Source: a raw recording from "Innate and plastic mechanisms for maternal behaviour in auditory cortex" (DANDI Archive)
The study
The authors image calcium in excitatory or inhibitory neurons of the auditory cortex of female mice while playing pure tones, recorded pup distress calls, or calls morphed in tempo. They ask how much of the cortex's sensitivity to pup calls is innate, and how experience with pups and oxytocin shape it. 'Prototypical' calls have the most common interval between syllables.

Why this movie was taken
It is one of many recordings in a series following virgin females from before to after their first pup retrieval. Mouse NV47 (C57BL/6) was co-housed with a mother and litter, tested for retrieval every 12 hours, and imaged here 24 h before first retrieving. The session label lists calls j1a and j3a (non-prototypical) and j8a (prototypical); sound times are not stored. One grey panel: in vivo two-photon imaging of a calcium indicator (type not recorded) in inhibitory neurons; cells brighten as calcium rises with firing. The clip runs 0 to 59.14 s, 232 frames at about 3.9 per second, from raw frames 320-553 of 1220. A 3-frame (0.8 s) running mean and slight smoothing blur fast events. Contrast is fixed; no motion or bleaching correction. Scale not recorded; the picture may be rotated or mirrored. The excerpt was not chosen for its content and may be uneventful.

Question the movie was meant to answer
Do inhibitory neurons change brightness while prototypical and non-prototypical calls are played, and if so which cells and when?

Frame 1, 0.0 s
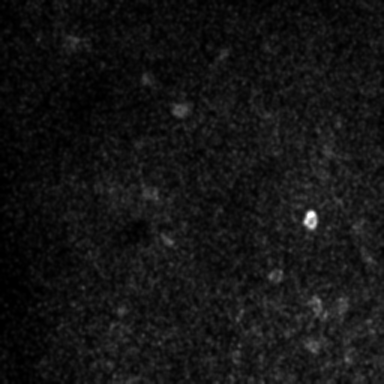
The movie looks into the auditory cortex of a virgin female, 24 h before she first retrieves a pup, where only inhibitory neurons carry a calcium indicator. These interneurons are a minority of cortical cells. In other work, they are driven by thalamic and local excitatory input, and by releasing GABA they set how strongly, and how precisely in time, excitatory neurons answer sound. When they spike, calcium enters through voltage-gated channels and the indicator brightens within a fraction of a second, then fades over a second or so as calcium is pumped out. The experiment asks whether calls with typical or altered syllable timing recruit these cells as maternal experience builds.

At the start, roughly ten dim cell bodies lie scattered through the tissue, consistent with a sparse population at low calcium. One neuron far outshines them. Its cytoplasm forms a bright ring around a darker nucleus, thickest at one pole, as expected if the indicator is largely kept out of the nucleus. It could be firing, but heavy indicator expression or chronically high calcium in an unhealthy cell would look the same. A single frame cannot separate these; rises and falls over the coming seconds could.

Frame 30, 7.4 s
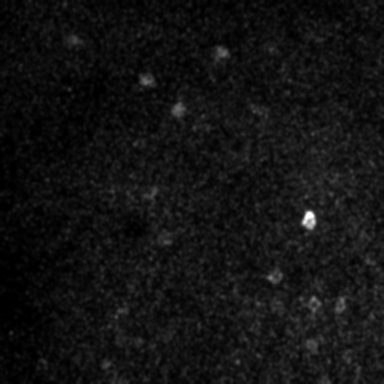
The brightest interneuron is probably firing in bursts on top of a high baseline. Its soma brightens from about 0.8 s, holds until 2.5 s with the nuclear gap nearly filled, dims by 3.3 s so that the ring reappears, brightens again to a peak at 6.1 s and is falling by 7.4 s. Repeated rises and decays over a second or so fit calcium entering with spikes and then being cleared, and they argue against a cell locked at constant calcium, though heavy expression could still add to the baseline.

Two dim interneurons far from it also gain signal: one more than doubles from its 3 s level to a brief peak near 6.1 s, and the other builds more slowly and is still raised at 7.4 s. A cell lying between them keeps nearly the same brightness, which suits selective recruitment better than a shift in focus or a whole-field change. The shared 6.1 s peak suggests common input. Without sound times, calls cannot be separated from spontaneous activity.

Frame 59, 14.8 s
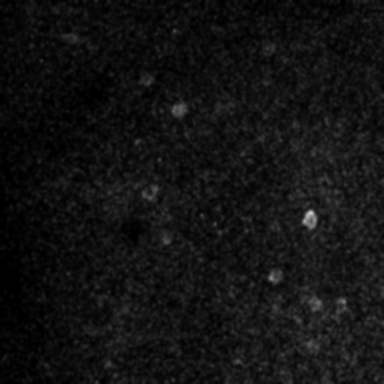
The brightest interneuron probably clears its calcium, fires another bout and then quiets. Its soma falls to about half its 6.1 s peak by 8.2 s, climbs in steps for two seconds to a new peak near 10.5 s, and then fades to its lowest level so far by 14.3–14.8 s, with the cytoplasmic ring still sharply outlined. A stepped climb fits repeated spikes adding calcium. The decline of nearly four seconds outlasts the second or so expected after a brief burst, so firing probably tapered off. Much of its earlier high signal was therefore probably calcium, which weakens the case for heavy expression or a chronically loaded, unhealthy cell.

A dimmer ringed neighbour also builds from about 8 s and stays raised from 9.5 to 11.3 s, and a more distant interneuron briefly shows a clear ring near 10 s. Shared input could recruit all three. Two distant interneurons, including the one still raised at 7.4 s, fade by 12.3–13.6 s, while the cell beside them stays close to its usual level. This argues against bleaching or general dimming. Whether a call drove the peak is unknown.

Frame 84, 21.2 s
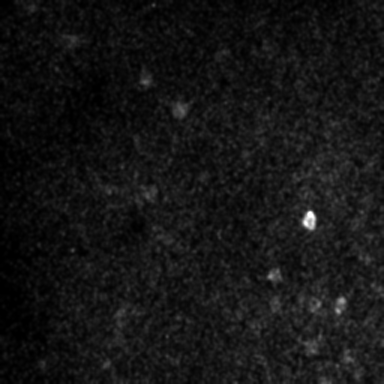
The brightest interneuron probably fires one bout and starts a second. It stays comparatively dim, with only a small rise near 16–17 s, until 18.4 s, brightens sharply by 19.2 s, sags by about a fifth to 21.0 s and is rising again at 21.2 s. Sagging so slowly suggests that some spiking continued, with calcium entering almost as fast as it was cleared. A focus shift explains the rise poorly: the cell shows a similar outline and dark nucleus at 14.8 s and 21.2 s, yet its cytoplasm is far brighter at the later time.

One dim interneuron nearby, the farther of a pair, does much the same: it brightens near 19 s, falls back by 20.2 s and has doubled again by 21.2 s. Onsets that match twice within three seconds suggest shared input to these two cells. Its partner in the pair shows no such rise, which favours selective activity over a field-wide change. Whether a call triggered it remains unknown.

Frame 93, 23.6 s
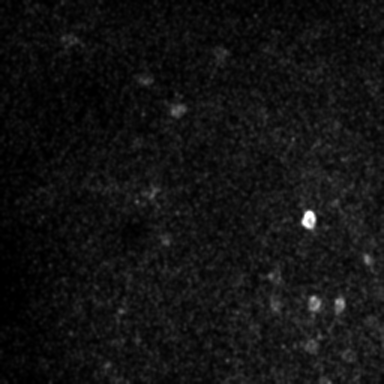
The brightest interneuron probably fires harder, and its neighbours join in sequence. Its soma brightens steeply from 21.2 s, and its nuclear gap fills by 22.5–22.8 s. The gap reopens by 23.6 s while the cytoplasm stays brighter than at 21.2 s, so calcium is probably only starting to fall. With the soma near the top of the display range, the filled gap does not show that calcium entered the nucleus.

One of the paired interneurons peaks first, at 21.8 s, about three times its resting signal. The barely visible cell at the field edge rises with it from about 21.2 s and peaks near 23.0 s. The other paired cell starts only from 22.5 s and has more than doubled by 23.6 s. The ringed neighbour fades throughout, to about half.

Peaks spread over two seconds in cells so close together are hard to produce by one change of depth. Probably a shared drive reaches them with cell-specific timing, or the cells fire in turn through their local connections. The neighbour's decline could be inhibition from these active cells, but clearance of its own calcium would look the same.

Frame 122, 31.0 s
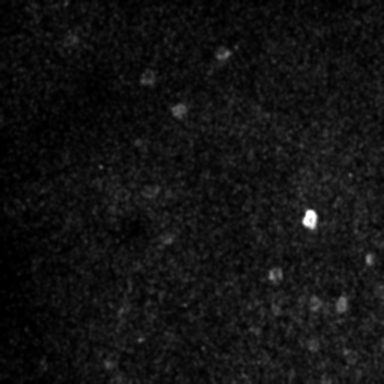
The brightest interneuron probably ends its bout and starts another. Its soma stays bright to 25.1 s, falls by nearly half within a second and a half, begins recovering from about 27 s and fills its nuclear gap at 29.7 s; by 31.0 s a small gap is back, so calcium may be just past its peak. It narrows at 26.1 s and blurs at 27.1 s, so slight movement may distort its shape, but other cells do not dim as a set.

The neighbour at the field edge follows the same course more strongly. It loses most of its signal by 26 s and then climbs to its brightest so far at 30.0 s, more than four times its 26 s level. Two distant interneurons also rise from about 28 s. Shared input could explain this common recovery. The ringed neighbour does the reverse, strongest around 26–28 s, which fits separate drive.

The second paired cell falls from its 23.6 s peak to half within 0.7 s and does not rebound, a calcium transient that simply cleared. Its partner dims too and regains signal only slowly. No call timing can be assigned.

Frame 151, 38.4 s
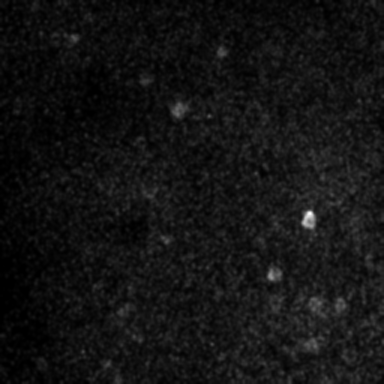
The brightest interneuron probably stops firing, gives one weaker bout, and quiets again. Its soma fades smoothly from 32 s, losing half of its excess within about 0.8 s, and bottoms out at 34.3 s. It then brightens by 34.8 s, builds to a modest peak at 36.1 s, falls back by 37.9 s and is starting to rise at 38.4 s. A smooth fall with a one-second half-time is what calcium clearance should look like, so the low near 34 s is probably a real pause in firing.

One of the paired interneurons follows it, falling by more than half to 33.8 s and peaking again at 36.4 s. Two distant interneurons and the field-edge neighbour also fade by about 34 s; one of the distant cells recovers clearly with the pair, while the edge cell stays faint. The ringed neighbour and the cell beside those distant ones hold roughly steady through the 33–34 s low, which argues against the tissue leaving focus. These cells therefore probably lose and regain a shared drive. None of the changes can be tied to a call.

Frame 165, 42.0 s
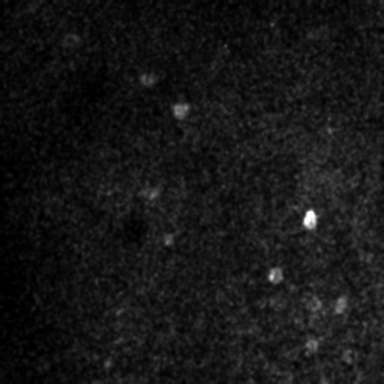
One of the paired interneurons probably fires a brief burst, the clearest single-cell calcium transient so far. Its soma leaps from 38.4 s to a peak at 39.2 s, four to five times its resting signal, is down to half by 39.9 s and is back near its starting level by 41.0 s. A fast rise and slower decay fit rapid calcium entry with spikes, followed by clearance. Its partner, a short distance away, stays dim throughout, so a focus shift is an unlikely cause, and the drive probably reached this cell selectively.

The brightest interneuron fires in the same episode. It starts rising at about 38.1 s, no later than its neighbour, nearly doubles to a peak at 39.7 s and falls back by 41.5 s. The ringed neighbour also peaks near 39.7 s and stays raised. Near-simultaneous onsets with staggered peaks suggest shared input met by different firing patterns.

At 42.0 s the brightest cell has jumped again, to almost twice its 41.5 s level, while the paired cell and one distant interneuron also begin to rise. A new shared bout is probably starting; no event can be linked to a call.

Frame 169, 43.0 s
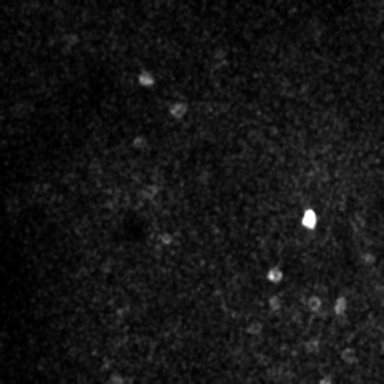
Several inhibitory neurons probably fire together in the bout that began near 42 s. The brightest interneuron keeps brightening, its nuclear gap closes by about 42.5 s, and it stays at the display ceiling through 43.0 s. One of the paired cells peaks at 42.5 s and is already falling at 43.0 s. One distant interneuron climbs from 42.0 s to more than double by 43.0 s, the ringed neighbour grows brighter, and two nearly invisible cells emerge, one as a crisp ring.

The haze between the somata, probably indicator-filled dendrites and axons, brightens by about a quarter from 41.5 s to a peak at 42.2 s and then fades, so a brief wave of activity probably passed through the neuropil as the somata began to rise.

The second paired cell keeps its place and brightness, and the tissue's fine texture does not change, so recruitment fits better than the brain sliding through the focal plane. Not all cells join: one distant interneuron is at its dimmest near 42.2 s. Whether a call or a change in arousal drove the event is unknown.

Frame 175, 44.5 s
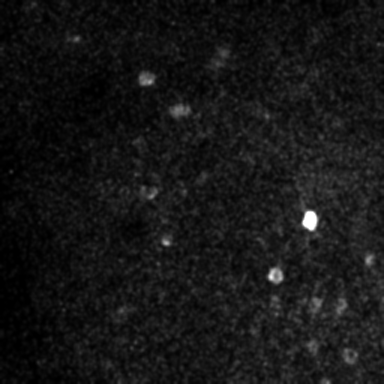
The shared bout probably deepens and spreads. The brightest interneuron stays at the display ceiling from 43.0 to 44.5 s with no nuclear gap, but its unclipped rim dips slightly by 43.5 s and then brightens by about a third, so calcium is still climbing in a second step. Its earlier signal halved within about a second once firing stopped, so this plateau probably needs continued spiking.

The ringed neighbour joins most clearly. It brightens steadily to about double its 41.5 s level, the strongest it has been, with its nucleus still outlined at 44.5 s. A cell in mid-field rises by more than half, the field-edge neighbour gains as much by 44.3 s, and the distant interneuron that rose near 42 s holds its high level. Another ringed cell also reappears by 44.5 s.

The paired interneurons take little part: one has already cleared most of its 42.5 s peak and its partner barely changes. Cells that rise at different rates among neighbours that stay put suggest inhibitory neurons recruited one by one within a common episode. No response to a call can be identified.

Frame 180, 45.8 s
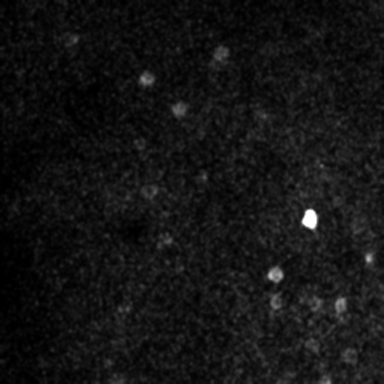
The population bout probably passes its peak. The brightest interneuron stays at the display ceiling with no nuclear gap, but its unclipped rim peaks near 45.1 s and has dimmed by 45.8 s, so calcium has probably begun to fall out of sight. It has still been high for over three seconds, well beyond one brief burst.

Other interneurons turn over at almost the same moment. The ringed neighbour peaks at 45.1 s, close to four times its level at the start of the movie, and is fading by 45.8 s. The mid-field cell peaks at 44.8 s and loses more than half its signal in a second. The distant interneuron peaks at 45.1–45.3 s and then drops. The haze of neurites fades over the same second. Near-simultaneous declines suggest that a shared drive is weakening.

Two cells run later: the field-edge neighbour dips near 45.1 s and then rebounds, and a faint cell beside the ringed neighbour brightens to show its nucleus at 45.8 s. Separate bursts would do this, although both are dim enough for slight movement to matter.

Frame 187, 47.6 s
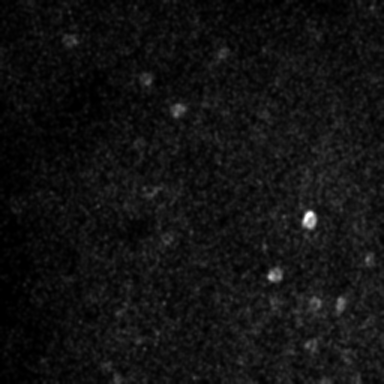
The population bout probably ends, and its members clear calcium. The brightest interneuron stays at the display ceiling to 46.6 s, its nuclear gap reappears at 47.1 s, and by 47.6 s the ring is open, with one side still near the ceiling. Its unclipped rim has been falling since about 45.3 s, so firing probably slackened well before the gap reopened. From its rise at 42.0 s this was the longest high-calcium episode so far, which favours repeated spiking over one brief burst.

The mid-field cell is back at baseline by 46.9 s. The ringed neighbour loses almost half its peak by 46.6 s, recovers a little near 47.4 s and fades again, so it probably fires a small further burst. The distant interneuron and the field-edge neighbour dim over the same second or two.

One paired interneuron breaks the pattern with a short transient of its own: it brightens near 46.1 s, about when the others are falling, and has lost most of the gain by 47.1 s. Inhibitory neurons close together are therefore not simply switched on and off as one group. Neither the decline nor this burst can be tied to a call.

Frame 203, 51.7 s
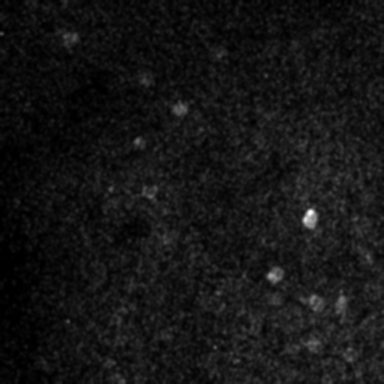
The brightest interneuron probably finishes clearing calcium from its long bout, then begins firing again. Its soma dims steadily from 47.6 to 49.7 s, stays low through 51.2 s with its nucleus visible, then brightens by 51.7 s, most strongly at one pole. A decline over about two seconds, now below the display ceiling, fits calcium being pumped out after spiking stops. The rebound fits renewed calcium entry, but is less secure: the tissue's fine texture changes around 50–51 s, more than at any other time so far, so the brain probably shifted slightly then.

The distant interneuron and the field-edge neighbour reach low levels with it, and one paired cell dims too, as expected if all have stopped firing. The ringed neighbour settles at about half its 45 s peak, still well above its level early in the movie, and the cell beside the distant interneuron holds steady. Those two argue against general dimming as the main cause.

A small mid-field cell emerges at 51.7 s together with the brightest cell's rise, which favours a shared onset over a depth shift. No call timing can be assigned.

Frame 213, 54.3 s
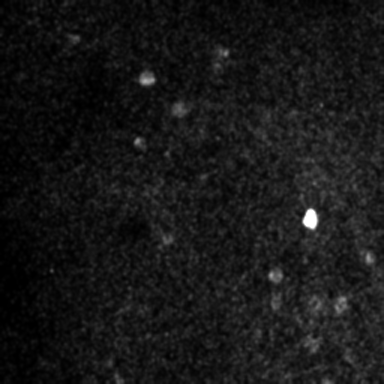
The brightest interneuron probably does start a new bout, in company with several other cells. Its soma jumps by 52.2 s with the nucleus still visible, levels off with a slight gap at 53.5–53.8 s, and climbs again to reach the display ceiling throughout by 54.3 s. Its outline at 54.3 s nearly matches that at 51.7 s, so calcium entry explains the rise better than a new section through the cell, and the two steps suggest repeated spiking.

A distant interneuron more than triples between 51.7 and 52.7 s and stays high to 54.3 s, while the cell nearest it changes little, which favours selective, sustained firing. The small mid-field cell stays bright, and the field-edge neighbour peaks near 52.2 s, dips by 53.3 s and partly recovers. The ringed neighbour and one paired cell give only a brief rise near 52.2 s before fading, and another distant cell climbs gradually from about 52.5 s.

Onsets bunched within half a second suggest shared input, perhaps sound or arousal, but without call times this is a guess. Afterwards some cells keep firing and others stop, so each probably shapes the common drive in its own way.

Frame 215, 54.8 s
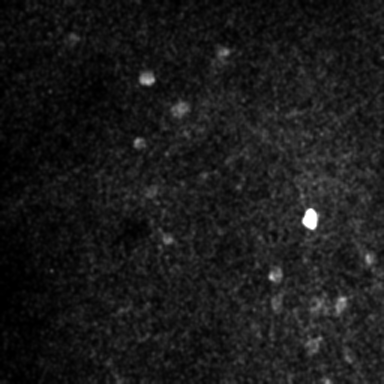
A brief wave of activity probably sweeps the inhibitory network while the brightest interneuron keeps firing. Its soma stays at the display ceiling with no nuclear gap, but its unclipped rim brightens by about a third from 54.3 to 54.8 s, so calcium is still rising.

The haze between the somata brightens at the same time, to about half above its 53.5 s level in the tissue around this cell and much less elsewhere. Within the dark vessel outlines it hardly changes. The haze is probably indicator-filled dendrites and axons, so their calcium is probably rising together. A faint, thin strand running outward from the cell's narrower end is probably one of its dendrites.

Somata share the wave. The distant interneuron, the small mid-field cell, one paired interneuron and even the otherwise steady cell beside the distant one all brighten by 54.8 s. A jump in laser power would brighten everything in proportion, and it does not. Strong local input, or firing of nearby axons, would fit. Because neighbouring frames share averaged data, the order of events within this half-second cannot be read, and no call can be assigned.

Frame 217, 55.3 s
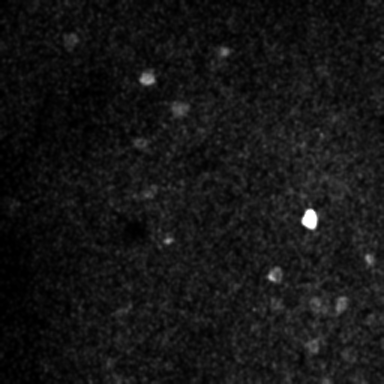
The brief wave in the neuropil dies away while the brightest interneuron holds its calcium. Around this cell the haze of dendrites and axons loses most of its extra brightness between 54.8 and 55.3 s, and the thin strand beside the cell fades with it. A rise and fall within about a second fits a short volley in those neurites. The tissue's fine texture stays the same, so a change of depth is a poorer explanation.

The soma of the brightest cell stays clipped with no nuclear gap, and its rim is near its peak around 55.0–55.3 s. Neurites usually clear calcium faster than a soma because they have more membrane for their volume, so the cell body could outlast its own dendrites without firing more.

Other cells split in the same way. The small mid-field cell loses nearly half its signal and the cell beside the distant interneuron returns to its usual level, while the distant interneuron dims only slightly. The latter probably still fires or clears slowly. No response to a call can be identified.

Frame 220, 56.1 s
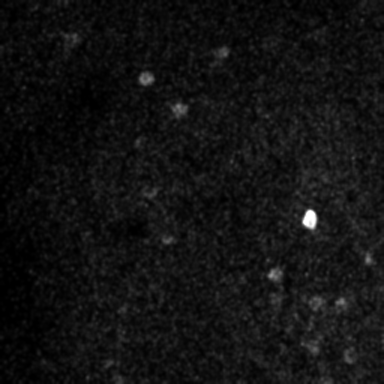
The brightest interneuron probably begins clearing calcium, ending a bout of about four seconds. Its soma stays at the display ceiling through 55.8 s; by 56.1 s it has narrowed and a small nuclear gap has reopened near its base. Its unclipped rim has already lost over a third of its brightness since 55.3 s, so the decline started soon after the neuropil wave faded.

The distant interneuron that rose near 52 s falls in step, losing close to half its signal by 56.3 s to leave a dimmer, even ring around its nucleus, while the cell nearest it holds steady. Two cells that rose together and now fall together, with a quiet neighbour alongside one of them, probably share an input. One paired interneuron and the small mid-field cell fade as well.

The ringed neighbour dips a little, and a faint ringed cell brightens for under a second around 55.8 s, when the others are falling, so some cells still fire on their own schedule. Neither the bout nor its end can be tied to a call.

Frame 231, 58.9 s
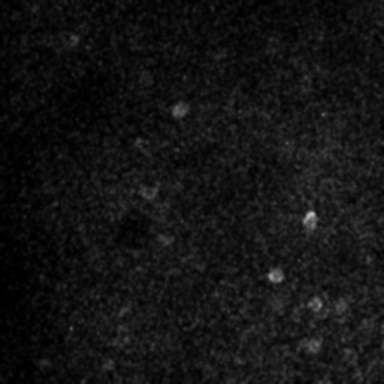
The brightest interneuron probably stops firing and clears most of the calcium from its latest bout. Its soma falls quickly from the display ceiling between 56.1 and 57.1 s, then more slowly to 58.4 s, leaving a dim ring around the nucleus with one pole brightest at 58.9 s. The signal halves in just under a second, and a fast, then slowing decline is what calcium removal should produce once spike-driven entry ends. Clearance this quick means the four-second bouts needed repeated spiking. It also supports the view that calcium, more than heavy expression, made this cell so bright.

The distant interneuron that rose near 52 s fades to near background by 58.4 s, while the cell nearest it stays visible. The field-edge neighbour and another distant cell fade too, so a shared input has probably been withdrawn, though slight movement toward the end may add to the dimming.

The ringed neighbour does the opposite: it brightens by about a third to a peak near 57.9 s, strongest on one side. That argues against general dimming and probably marks a small burst of its own. As the clip nears its end, no bout can be assigned to a call.

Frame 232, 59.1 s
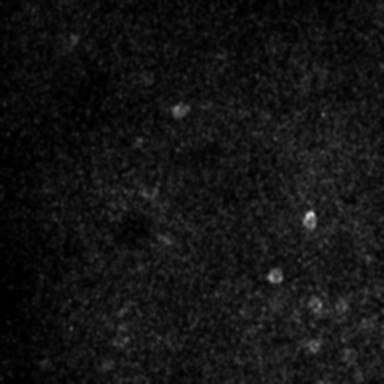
The brightest interneuron has probably finished its bout and rests at low calcium as the clip ends, its cytoplasm a clear ring around the nucleus. The ring brightens slightly from 58.9 to 59.1 s, but the nucleus sharpens too. A small focus shift could do this, and a quarter of a second of averaged data is too short to show a new bout.

Over the minute, this cell repeatedly rose and fell, from under a third of its peak to the display ceiling. It was not alone: the distant interneuron, the field-edge neighbour and one mid-field cell tended to rise with it, most clearly in the bouts near 42–47 and 52–56 s. One paired cell gave a sharp transient near 39 s and its partner a single one near 23.6 s, while the ringed neighbour followed a course of its own. A few cells hardly changed. Some inhibitory neurons therefore probably fire in shared bouts, with others independent or silent. Without sound times, the clip cannot show whether prototypical calls, altered calls or spontaneous activity drove them.

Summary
Cortical inhibitory interneurons release GABA to shape how strongly, and when, excitatory neurons answer sound. Their spikes let calcium in, so the indicator brightens, then fades as calcium is cleared. Here one interneuron repeatedly gained and lost calcium. It peaked near 1–2, 6 and 10 s, quieted by 14.8 s, and rose again from about 19 to 25 s and near 30 s. Weaker bouts peaked near 36 and 40 s, and it was at the display ceiling for much of 42–47 s and 52–56 s, low near 50 s between them. By 59.1 s it was a dim ring, dimmer than at 0.0 s, so steady heavy expression cannot explain its peaks. Other cells joined. A distant interneuron and the field-edge neighbour averaged about three times brighter when it was high than when it was low, while four or five cells hardly changed. A ringed neighbour rose almost four-fold to 45.1 s on a course of its own. Paired cells gave brief transients near 22, 23.6 and 39 s. The same fine structure is in view whether the brightest cell is high or low, so movement is a minor factor except near 50–51 s.

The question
The movie answers this partly. Some inhibitory neurons do change brightness, and more than one. The brightest cell is the clearest, shown by 17.9–21.2 s, 50.9–54.3 s and 56.1–59.1 s. The paired cell at 38.4–41.0 s is the best selective event, because its partner stayed dim. The distant cell at 51.7–58.4 s is also secure, because the cell beside it held steady. The ringed neighbour at 41.5–46.6 s is another. The movie does not show whether calls caused any of this: sound times are missing, so prototypical calls, non-prototypical calls and spontaneous activity cannot be told apart. Recordings of the same field with pure tones, and with prototypical calls alone, show the brightest cell fluctuating in similar bouts, so the bouts as such are not special to this mix of calls. Aligning the full recording to the sound log could settle what is.

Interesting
First, the brightest interneuron stays high for about four seconds at a time (42–47 s and 52–56 s), yet its signal can halve in roughly a second once it stops. Slow clearance is therefore unlikely, and repeated spiking is probable. Sounds, arousal or locomotion could drive it; in other work, individual somatostatin interneurons in auditory cortex were raised or lowered by arousal [PMC10216262]. Tracking pupil and running, and recording spikes from the cell, would help.

Second, the distant interneuron, the field-edge neighbour and a mid-field cell rise with the brightest cell, and do so again in the tone and prototypical-call recordings. They may be a lasting group that shares input. Electrical coupling can synchronise interneurons, as shown in layer 1 [PMC4987578], but these cells lie far apart, so common input seems likelier. I am fairly confident of the grouping, less so of its cause. Identifying the subtypes and removing sound and running from the traces would test it.

Third, the haze between somata brightens for about a second at some onsets, near 42.2, 52.0 and especially 54.8 s, when it gains about half in the tissue around the brightest cell and fades before that cell does. It may be a volley in dendrites and axons whose calcium clears faster than the soma's. Confidence is moderate, since the link is weak in the other recordings. Faster, unclipped imaging could establish the order.

